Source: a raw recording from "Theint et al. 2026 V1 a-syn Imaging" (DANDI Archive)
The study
The authors inject primary visual cortex (V1) of Thy1-jRGECO1a mice with alpha-synuclein pre-formed fibrils, which seed aggregates, or a control solution. They image the awake mice through a cranial window over the following months, asking how cortical alpha-synuclein pathology affects spontaneous and visually evoked neuronal activity.

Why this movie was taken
It is one of many recordings made for that comparison, not chosen for what it shows. Awake head-fixed mouse 408, 4 months after injection (fibrils or control not stated), upper layers of V1, 56 µm deep, two-photon. Red jRGECO1a brightens in neurons and their processes when they fire; it does not report aggregates. Left: fluorescence, fixed contrast. Right: same field, dF/F above each pixel's 30th percentile in this clip, black 0% to white +68%; faint flickering grain is photon noise. By protocol, gratings in one of 8 directions appeared to the opposite eye for 1 s, with 3 s gray between; onsets and directions are not in the file. The clip is 600 of 1500 raw frames (10 Hz), averaged in fours: 150 frames, about 0.4 s apart, 0 to 59.6 s. Aligned rigidly and smoothed; motion in depth remains. Pixels 1.1 µm.

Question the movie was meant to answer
Which neurons or processes, if any, change in fluorescence while gratings are shown, when, and how strongly?

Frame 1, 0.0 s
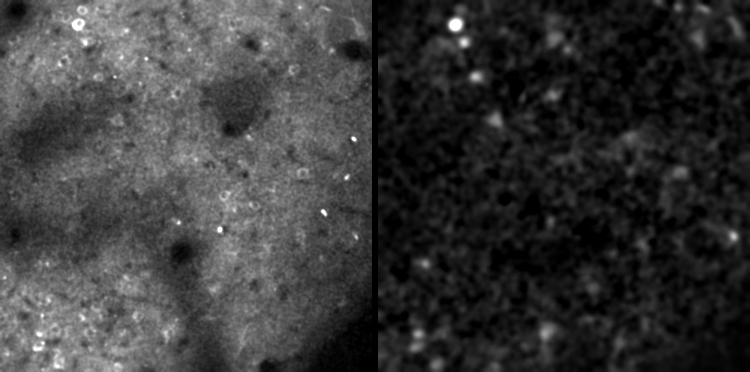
This field of awake mouse V1 holds a dense felt of dendrites and axons, probably mostly layer 1, with scattered small cell bodies that suggest the plane grazes the top of layer 2, especially in the lower left cluster. The somata appear as rings because jRGECO1a fills the cytoplasm and largely spares the nucleus. Blood vessels carry no indicator, so the round dark holes are probably vessels crossing the plane, and the broad dim bands are probably shadows of vessels above.

When a neuron spikes, calcium enters through voltage-gated channels and binds the indicator, which brightens quickly and fades fast: in V1 of anaesthetised Thy1-jRGECO1a mice the signal halves in about 0.1 to 0.2 s after a grating response (PMC6181368). A signal that lasts through several 0.4 s steps therefore implies continued spiking. V1 neurons are typically tuned to orientation or direction, so each grating should recruit only a subset, on top of spontaneous and arousal-linked activity. The study asks whether seeded alpha-synuclein changes this balance.

At this moment activity is sparse. One ring-shaped soma at the upper left is near or above the +68% ceiling, its close neighbours are moderately to strongly raised, and a few lower-left cells are weakly so, while most neuropil sits near baseline. Several compact, very bright bodies on the right, about 5 to 7 µm wide, show little dF/F. They may hold indicator trapped in lysosomes, where jRGECO1a accumulates and raises resting brightness while blunting responses (PMC4846379). Whether a grating is on cannot be told.

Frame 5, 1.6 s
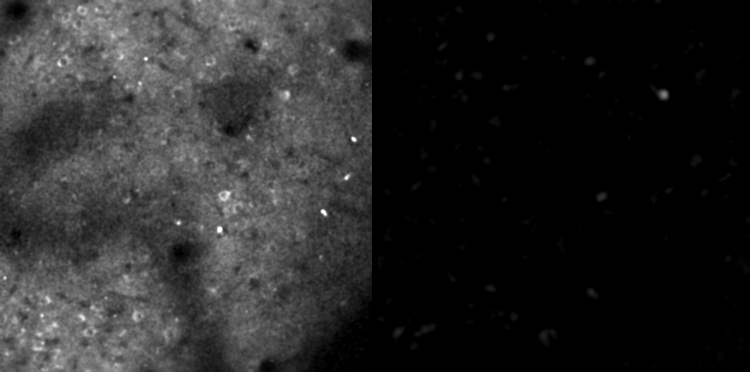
V1 shows a broad joint event 0.8 s in, while the cells active at the start fall quiet. The bright upper-left soma had already dimmed by 0.4 s. Then a soma beside the large dark vessel shadow reaches about the +68% ceiling, and a mid-field soma with a short attached process is nearly as strong. Several lower-left and upper-left cells rise by roughly +45 to +65%. The neuropil rises across the whole field by about 20%, strongest mid-field, as expected if many dendrites and axons share input. A grating or a brief arousal change could do this; without onset times neither can be chosen.

The two main somata stay bright through 1.2 s, so they probably kept firing. By 1.6 s only the vessel-side soma is faintly raised and the neuropil is back at baseline. This one-step fall does not require brain movement: with a half-decay of 0.1 to 0.2 s (PMC6181368), one 0.4 s step is enough for most of the signal to clear once input stops. Small depth motion may still contribute.

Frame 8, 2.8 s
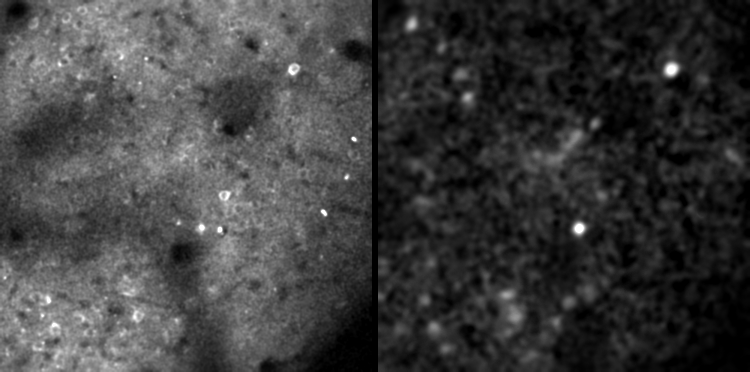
Over this interval V1 recruits different single neurons one after another, not one joint volley. The vessel-side soma is quiet by 2.0 s, when two upper-left somata rise moderately and then fade. A soma at the right edge of the lower-left cluster rises at 2.0 s, peaks at 2.4 s and is falling by 2.8 s. A ring-shaped neighbour of the vessel-side soma starts at 2.4 s and reaches the +68% ceiling at 2.8 s. A compact body between the steadily bright ones does the same. It is barely visible at rest, so it is probably a small soma or a thick dendrite cut across. Their strong, local, stepwise rise beside unchanged neighbours fits bursts of spikes better than motion.

A short oblique streak of mid-field neuropil also rises weakly at 2.8 s, possibly a dendrite or axon bundle. The broader neuropil returns in one step at 2.0 s and then holds at a modest level, as renewed and sustained background input would produce. Grating-driven and spontaneous firing remain indistinguishable.

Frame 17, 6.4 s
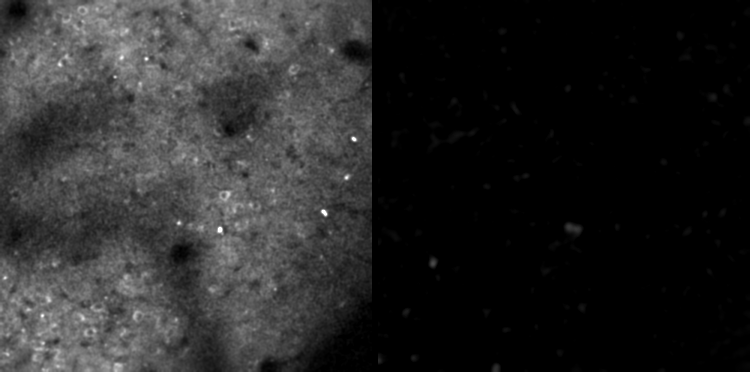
V1 shows a distributed joint response, then returns to isolated firing and near silence. The vessel-side neighbour and the compact body fall steeply by 3.2 s. At 4.0 s many scattered somata are raised together, including the upper-left soma that led at 0 s and its close neighbours, along with a thin process beside the upper-right vessel, probably a dendrite or axon carrying calcium along its length. Most have faded by 4.8 s. The upper-left group thus repeats one 4 s grating period after its first rise. That fits a visual response, although two events cannot establish locking and the 0.8 s event does not share this timing.

The soma at the lower-left cluster's right edge, which peaked at 2.4 s, reaches the +68% ceiling at 4.4 s, stays there at 4.8 s and falls to a weak level by 5.2 s, so it probably spiked throughout that stretch. An upper-field soma rises moderately from 4.8 to 5.2 s. The compact body's site reactivates by 5.2 s and is bright but elongated at 5.6 s, suggesting an attached or adjacent process. By 6.4 s almost all neuropil lies at or below baseline, which favours a lull in shared input.

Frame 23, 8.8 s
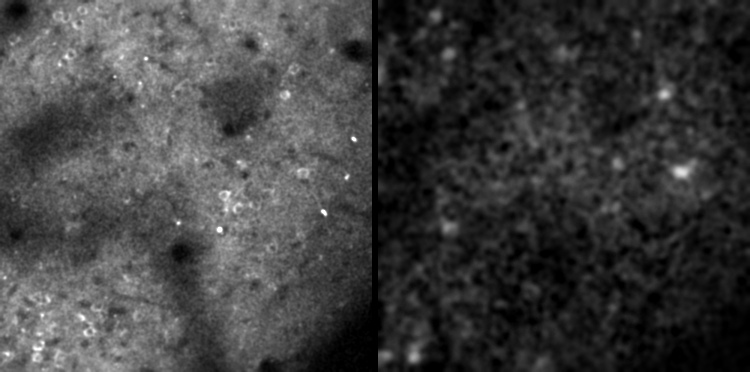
V1 comes out of its near-silent state with a few isolated somatic transients, then a broader joint event at 8.8 s. The neuropil recovers first, weakly in the upper half at 6.8 s and across most of the field by 7.6 s, so background input returns unevenly. At 8.0 s one upper-left and one lower-left soma rise sharply. The lower-left cell is near baseline by 8.4 s, and the upper-left one has also faded strongly while a close neighbour takes over as the brighter of the two, so each probably fired its own short burst. This upper-left soma is the one that fired at 0 and 4.0 s, so it has now risen at three successive 4.0 s intervals, as a cell driven by each grating would.

At 8.8 s neuropil rises strongest in the upper and middle field, with a soma beside the large vessel shadow, a brighter one further right and weaker scattered cells. Shared synaptic input would explain this, and firing itself makes faint rings easier to see. The joint events at 0.8, 4.0 and 8.8 s are unevenly spaced, although the first and last lie two cycles apart.

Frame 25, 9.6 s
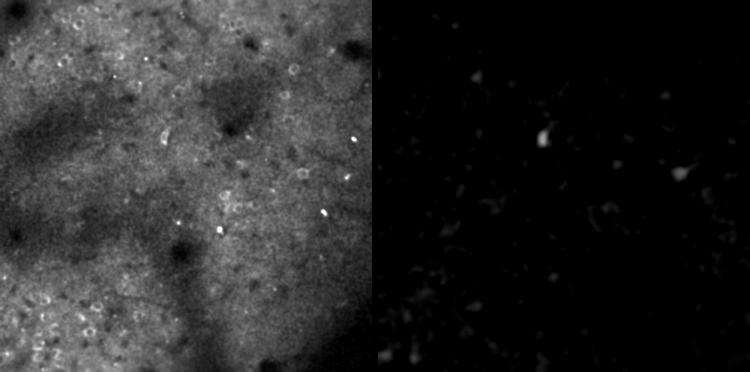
The joint event ends, and one neuron begins firing as the rest of the field goes quiet. The neuropil fades in two steps, much weaker by 9.2 s and almost entirely at or below baseline by 9.6 s, consistent with shared input ending. The strongest right-hand soma dims progressively over both steps, from about +59% to +40% and +24%. That is slower than the indicator alone would fade, so its firing probably tapered off. A short process beside it, probably a proximal dendrite, stays faintly raised. The soma beside the large vessel shadow holds most of its signal to 9.2 s and then falls to near baseline, so it probably fired longer than the neuropil. The lower-left cells also fade.

Against this decline, an elongated mid-field cell left of that shadow rises weakly at 9.2 s and clearly at 9.6 s, to about +40%, with a faint process above it. Its rise as the neuropil falls favours its own spikes over shared input. Its faint resting outline is already present, and the tissue around it keeps the same appearance while it brightens, so a shift in depth is an unlikely cause.

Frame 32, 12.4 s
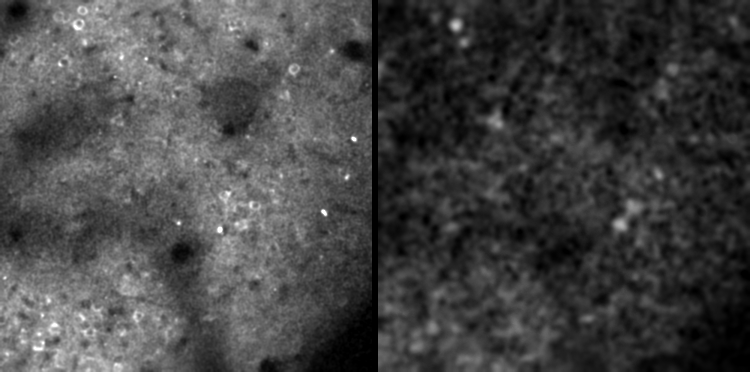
V1 emerges from its quiet phase through a succession of brief local responses, ending in a broader event at 12.4 s. The elongated cell is still raised at 10.0 s and near baseline by 10.4 s, as a short burst would be. The neuropil returns on the upper right at 10.0 s, then field-wide by 10.4 s.

The soma at the lower-left cluster's right edge jumps near the +68% ceiling at 10.4 s while its neighbours change little, favouring a spike burst. At 10.8 s, as the neuropil weakens, a soma left of the large vessel shadow reaches the ceiling, an upper-left one rises to about +56%, and several scattered cells follow. A far lower-left pair strengthens from 11.2 to 11.6 s, then fades. Two adjacent right-of-centre somata rise at 12.0 s and remain active at 12.4 s, perhaps sharing input.

The curved process beside the upper-right vessel, active at 4.0 s, brightens again at 12.0 s and fades over the next step. At 12.4 s the upper-left soma that fired at 0, 4.0 and 8.0 s rises once more, with the central and lower-left neuropil. These recurrences near multiples of 4.0 s make a grating-driven response in this soma and process increasingly likely.

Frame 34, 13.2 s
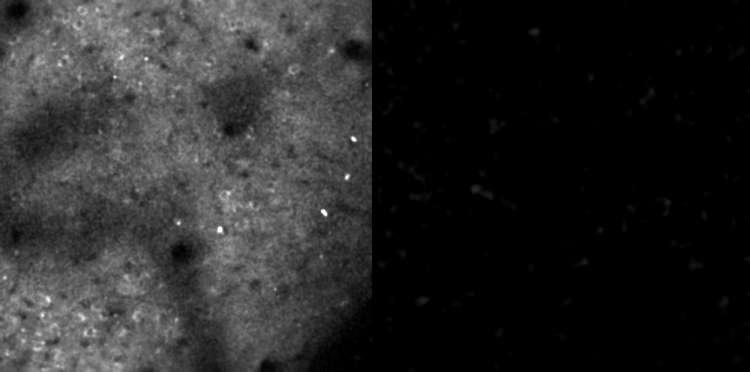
The joint event ends within two steps, and V1 returns to near silence. By 12.8 s the neuropil has weakened and the adjacent right-of-centre somata have lost nearly all their signal. The brightest upper-left soma fades more gradually, still raised at 12.8 s, so it probably fired a little longer. As shared activity declines, a lower-left soma briefly brightens, and a small cell left of centre rises with a short attached process, probably a proximal dendrite. The lower-left rise beside unchanged neighbours favours a short spike burst.

By 13.2 s almost every neuron and the neuropil lie at or below baseline; only the left-of-centre cell and its process remain faintly raised. Raw fluorescence dims field-wide and rings look fainter, as expected when calcium falls in all processes at once. One 0.4 s step is long enough for this indicator to clear (PMC6181368), so withdrawn input is a sufficient explanation, with small depth motion a possible addition.

Similar dips followed the earlier joint events. Grating cycles or arousal could set this alternation, but neither is recorded in the file.

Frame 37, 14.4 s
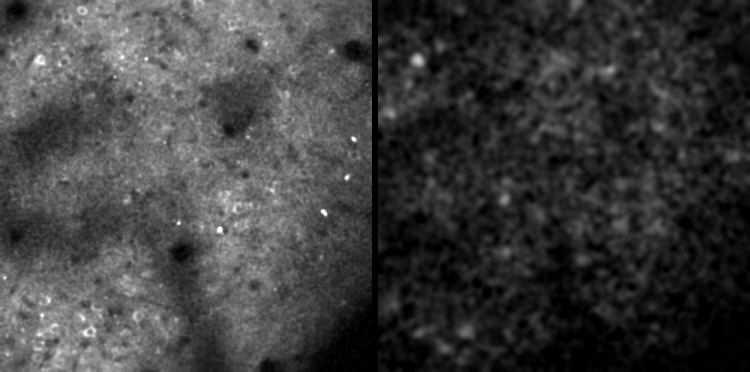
V1 fires another joint burst at 13.6 s, centred on the lower-left cell cluster. One soma there and one just right of the large vessel shadow reach about the +68% ceiling, while two upper-field somata and several lower-left neighbours rise somewhat less. At 14.0 s the strongest lower-left soma and a neighbour stay clearly raised and the vessel-side soma is dimmer; all are near baseline by 14.4 s. These somata outlast the neuropil, which fits slightly longer firing or slower clearance in cell bodies. A small left-of-centre soma keeps a local signal throughout, and a different upper-left soma starts firing at 14.4 s.

The neuropil switches on, off and on again in 0.4 s steps, from about +17% to below baseline and back. Input arriving in short volleys could do this, because the indicator halves in 0.1 to 0.2 s (PMC6181368). In other V1 recordings neuropil fluctuations are coherent over at least 200 µm (PMC5519560), which fits the field-wide reach here. The vessels, steady bright bodies and most resting rings stay in place across these steps, so movement between two depths is not needed, although small shifts may add. The burst follows the 12.4 s event by only 1.2 s, too soon for successive grating onsets to explain both.

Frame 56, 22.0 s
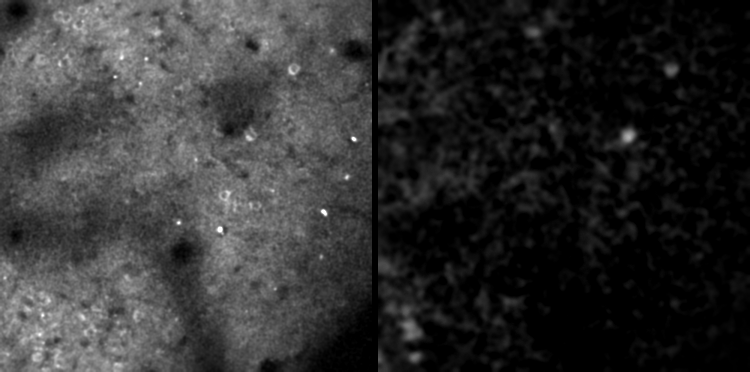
V1 keeps recruiting individual neurons, and two patterns now stand out: cells that fire irregularly and a small group that returns every 4 s. The upper-left soma that led at 0 s rises again at 16.0 s and more weakly at 20.0 s, and the curved process beside the upper-right vessel follows at 16.4 and 20.0 s. With 0, 4.0, 8.0 and 12.4 s, this makes six rises in step with the 4 s grating cycle, so a visual response is now the likeliest cause.

To the right of the large vessel shadow, two neighbouring somata mostly light up at different times. One is raised at 15.6 and 18.4 s. The other, a clear ring, is raised at 16.8 s, near or at the +68% ceiling at 18.8 and 19.2 s, still active at 19.6 s and weaker at 22.0 s. The ring rises whether the neuropil is raised or near baseline, which favours its own spiking.

The soma at the lower-left cluster's right edge is strongly raised at 18.4 to 18.8 s and again at 20.8 s, when little else is active. At 19.6 s several cluster cells and their neuropil rise together, probably from shared local input. A right-of-centre soma peaks at 17.6 s, and an upper-field body is strong at 20.8 s but faint by 22.0 s, when a soma touching the vessel shadow leads.

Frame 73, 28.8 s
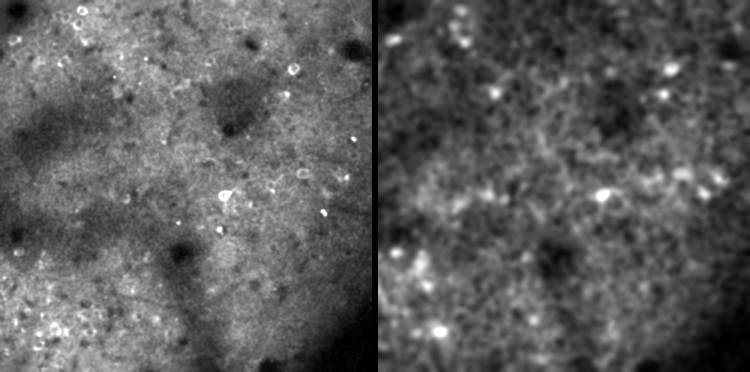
V1 moves through a series of strong single-cell bursts to the broadest joint activation so far. At 22.4 s the vessel-touching soma and one upper-left of it reach the +68% ceiling together. A far lower-left soma, weakly raised at 22.0 and 23.2 s, reaches the ceiling at 24.0 s and is still there at 24.4 s, when nearly everything else is at or below baseline. Outlasting its surroundings by a full step strongly favours its own spike burst. The upper-left soma in step with the grating period fires again at 24.0 s and reaches near the ceiling at 28.0 s, each time with the curved process.

At 25.6 s scattered cells rise, including a ring right of centre, and a soma at the upper edge fires almost alone at 26.0 s. At 26.4 s two bodies beside the lower vessel light up with thin oblique processes, probably dendrites sharing their calcium rise; both are dark by 27.6 s. The ring right of the large shadow reaches the ceiling at 28.4 s.

By 28.8 s somata across the field and nearly all the neuropil are raised, the neuropil by about 28%, while the lower vessel stays dark. Bright somata appear without matching losses elsewhere, which fits widespread calcium entry. A grating, arousal or both could drive it.

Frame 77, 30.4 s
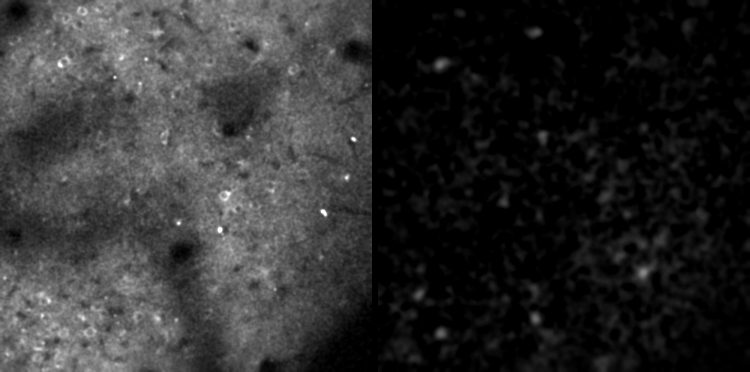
The joint activation weakens sharply, partly rebounds at 30.0 s, and gives way to near silence by 30.4 s. The neuropil falls from about +28% to +9% by 29.2 s, within one step, as this fast indicator allows when shared input stops. One upper-left soma stays strongly raised, and the strongest mid-field soma and the brightest lower-left soma keep moderate signals through 29.6 s, favouring continued firing in them.

At 30.0 s the neuropil rises again to about +17%, strongest right of the lower vessel. The lower-left soma, a body left of that vessel and another to its right reach the +68% ceiling. The body left of the vessel is nearly dark on either side of this one step, so it probably fired one short burst: its surroundings show no loss of other outlines that would mark a new plane. The elongated mid-field cell also fires again, to about +53%, and keeps a little signal at 30.4 s. A brief second volley of shared input, carrying these cells above threshold, would explain the rebound. Its cause, grating or internal, cannot be told from this event alone.

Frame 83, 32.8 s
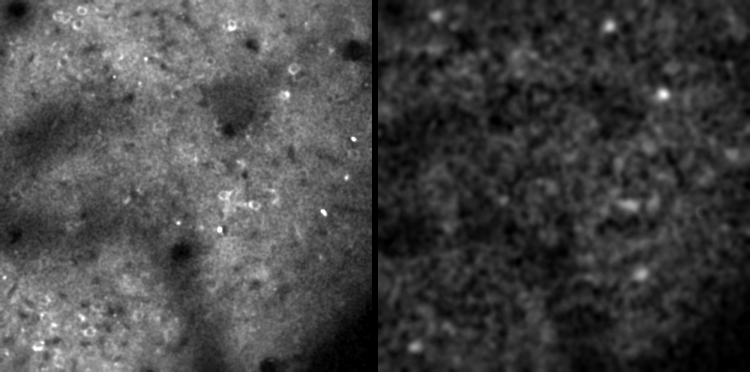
V1 moves from near silence through a series of single-cell transients to a broader rise at 32.8 s. At 30.8 s a ring-shaped soma right of the large vessel shadow and a soma touching that shadow brighten strongly while the neuropil stays at or below baseline, which favours their own spike bursts. Short faint processes flank the second, probably proximal dendrites. Both dim by 31.2 s and are near baseline by 31.6 s.

At 32.0 s the upper-left soma that follows the 4 s period reaches the +68% ceiling again, then fades over two steps. The curved process beside the upper-right vessel peaks with it, and is weaker at 31.6 s and 32.8 s when the neuropil is higher. The pair has now fired together at 0, 4.0, 12, 16, 20, 24, 28 and 32 s, too regularly for chance, so both are probably driven by the gratings.

The ring's neighbour starts at 32.4 s and is near the ceiling at 32.8 s, so these adjacent cells again fire separately. The neuropil rises field-wide by about 15% at 32.8 s, with newly bright mid-field cells, as shared input would produce.

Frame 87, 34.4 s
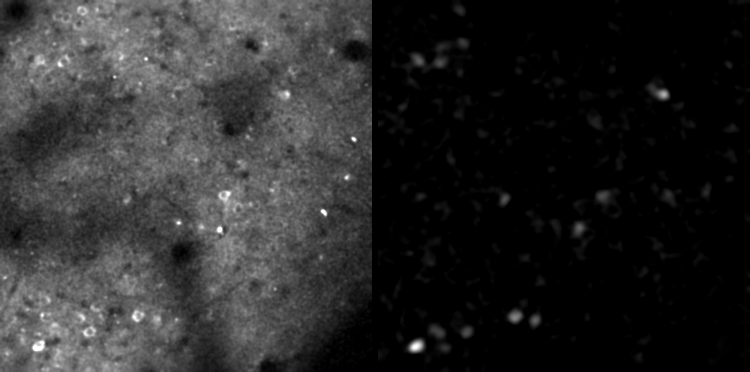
V1 passes from fading single-cell activity into a sharp joint burst led by the lower-left cluster. The bright soma right of the large vessel shadow drops to near baseline by 33.2 s, when one upper-left and one lower-left soma rise and then fade. Almost everything is quiet at 33.6 s.

At 34.0 s several lower-left somata reach or approach the +68% ceiling in one step. The same vessel-side soma, some mid-field bodies and most of the neuropil rise too, the neuropil by about 26%. By 34.4 s the neuropil is back below baseline, yet many of these somata stay raised, and the far lower-left one is still at the ceiling. With an indicator that halves in 0.1 to 0.2 s (PMC6181368), that cell must have gone on spiking after the shared input ended, whereas the neuropil's one-step fall fits rapid clearance.

The 13.6 s burst also centred on this cluster with the vessel-side soma, and one cluster soma was near the ceiling both times, so these neurons may share input. The 20.4 s interval is near five grating cycles, but spontaneous or arousal-linked recruitment remains equally possible.

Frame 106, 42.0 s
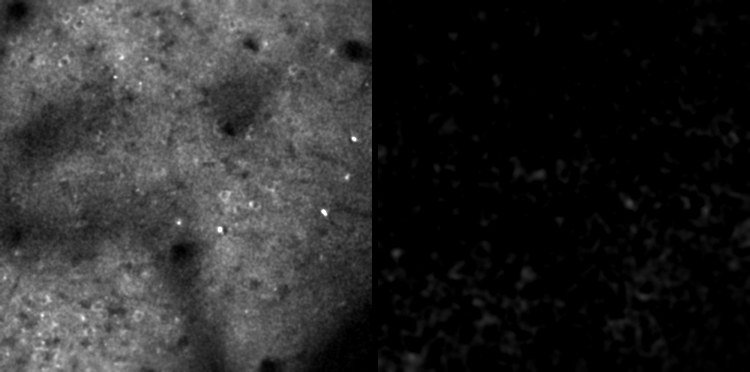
V1 clears the lower-left burst and shifts activity through other small groups before falling nearly silent again. By 35.6 s that cluster is at baseline, and the upper-left soma that follows the 4 s period begins to fire. It reaches the +68% ceiling at 36.0 s, stays strong at 36.4 s and is still raised at 37.2 s. It barely rises at 40.0 s, its first clear miss, so this response is not obligatory.

At 36.8 s upper-field and mid-field cells rise together, brightest in two bodies left of the large vessel shadow, one of them the elongated cell. The tissue around them keeps its appearance, so calcium entry is the better reading. The soma right of the shadow reaches the ceiling at 37.2 s, and its ring neighbour takes over at 38.4 to 38.8 s, again firing separately. The compact body between the steadily bright ones fires strongly at 38.8 to 39.2 s, and the far lower-left soma at 39.6 to 40.0 s. The soma at the lower-left cluster's right edge fires again at 40.8 s with a neighbour.

Neuropil signal favours the upper half at 36.8 s but the lower half at 42.0 s, when somata are nearly silent, so background input is not uniform across the field.

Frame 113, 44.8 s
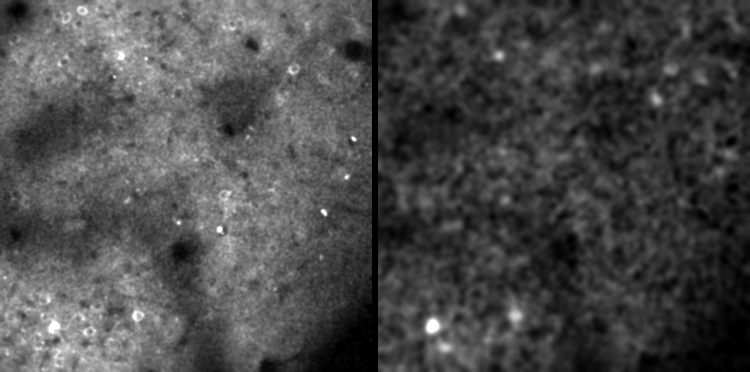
V1 comes out of silence through scattered single-cell firing, then a small lower-left burst with a field-wide neuropil rise. A right-of-centre soma reaches the +68% ceiling at 42.8 s and is still raised at 43.2 s within an oblique streak, possibly a dendrite holding calcium. At 43.6 s an upper-left soma reaches the ceiling for one step. At 44.0 s a close neighbour of the first soma is raised, along with one upper-left cell and, weakly, the curved process beside the upper-right vessel, on time with the 4 s period. The upper-left soma that usually joins it stays silent, so the members of this group can respond separately. The ring right of the large vessel shadow rises at 42.8 s and again weakly at 44.8 s.

At 44.8 s one lower-left soma jumps from baseline to the ceiling, the same cell that led the 13.6 s burst; the soma at the cluster's right edge and a third cell rise less. The neuropil rises by about 17% with them, as shared input would produce. This comes 10.8 s after the 34.0 s burst, about 2.7 grating cycles, which weakens a fixed stimulus phase for the cluster's joint firing.

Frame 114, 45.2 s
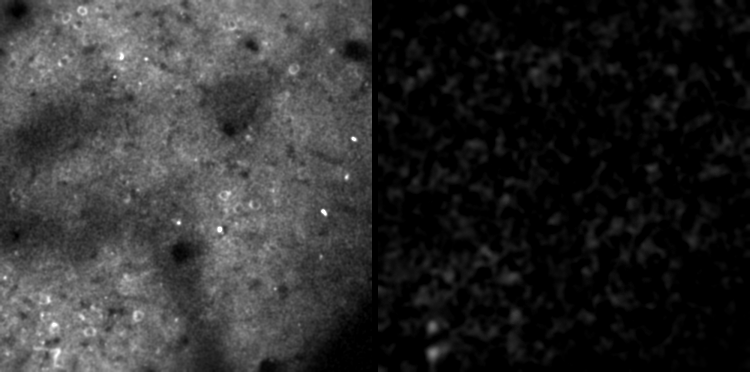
V1's small lower-left burst ends within one 0.4 s step, and the field returns to near silence. The soma that had reached the +68% ceiling keeps only a modest signal, the cell at the cluster's right edge is barely raised, and the third cell is no longer distinguishable. Because the strongest soma still stands above its surroundings, real calcium left from a spike burst remains the best reading for it.

Most neuropil drops close to baseline at the same time, as expected when shared input stops, because this indicator halves in 0.1 to 0.2 s (PMC6181368). Thin dark vessel-like streaks near the right edge look clearer, so a small depth shift may accompany the fall, but the steady bright bodies and most outlines are unchanged.

Just below the fading soma, an elongated body reaches about +35% for this one step. It brightens beside neighbours that lose nothing, so it probably fired its own short burst as the others fell silent. The burst itself cannot be tied to a grating.

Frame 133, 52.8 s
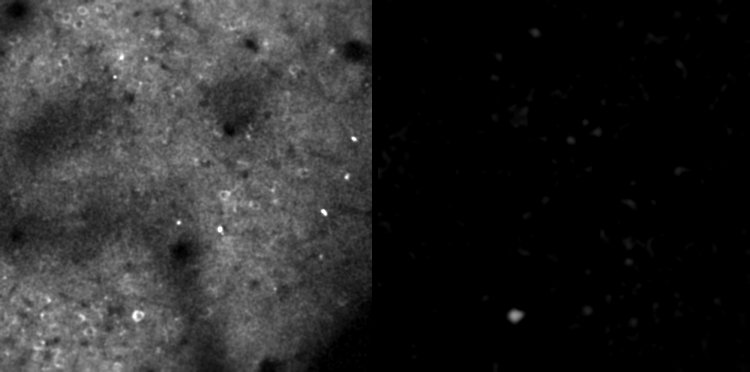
V1 moves from near silence through several changing groups of active cells, then narrows to one neuron firing almost alone. Only a ring right of centre and an upper-field soma are raised at 46.4 s. The neuropil returns by 47.6 s, strongest in the lower half. A soma on the far right reaches the +68% ceiling at 47.2 s, and at 48.0 s a right-of-centre soma does so together with the upper-left soma, its close neighbours and the curved process. That group thus resumes its 4 s rhythm after the soma's two missed cycles.

The soma right of the large vessel shadow is near the ceiling at 48.8 s and at it at 49.2 s, while its ring neighbour stays near baseline. At 49.6 s, when the neuropil is at its lowest of the clip so far, it is the only clearly raised cell, which is strong evidence for its own spiking. It is weakly raised at 50.4 s, when a short branched streak near the right edge suggests calcium entry in a dendrite. The ring fires at 51.2 s, and several lower-left cells follow at 51.6 s.

By 52.8 s the soma at that cluster's right edge dominates, its already visible ring brightening while its surroundings dim. It has fired repeatedly, alone and with the cluster, so it may be unusually excitable or well driven.

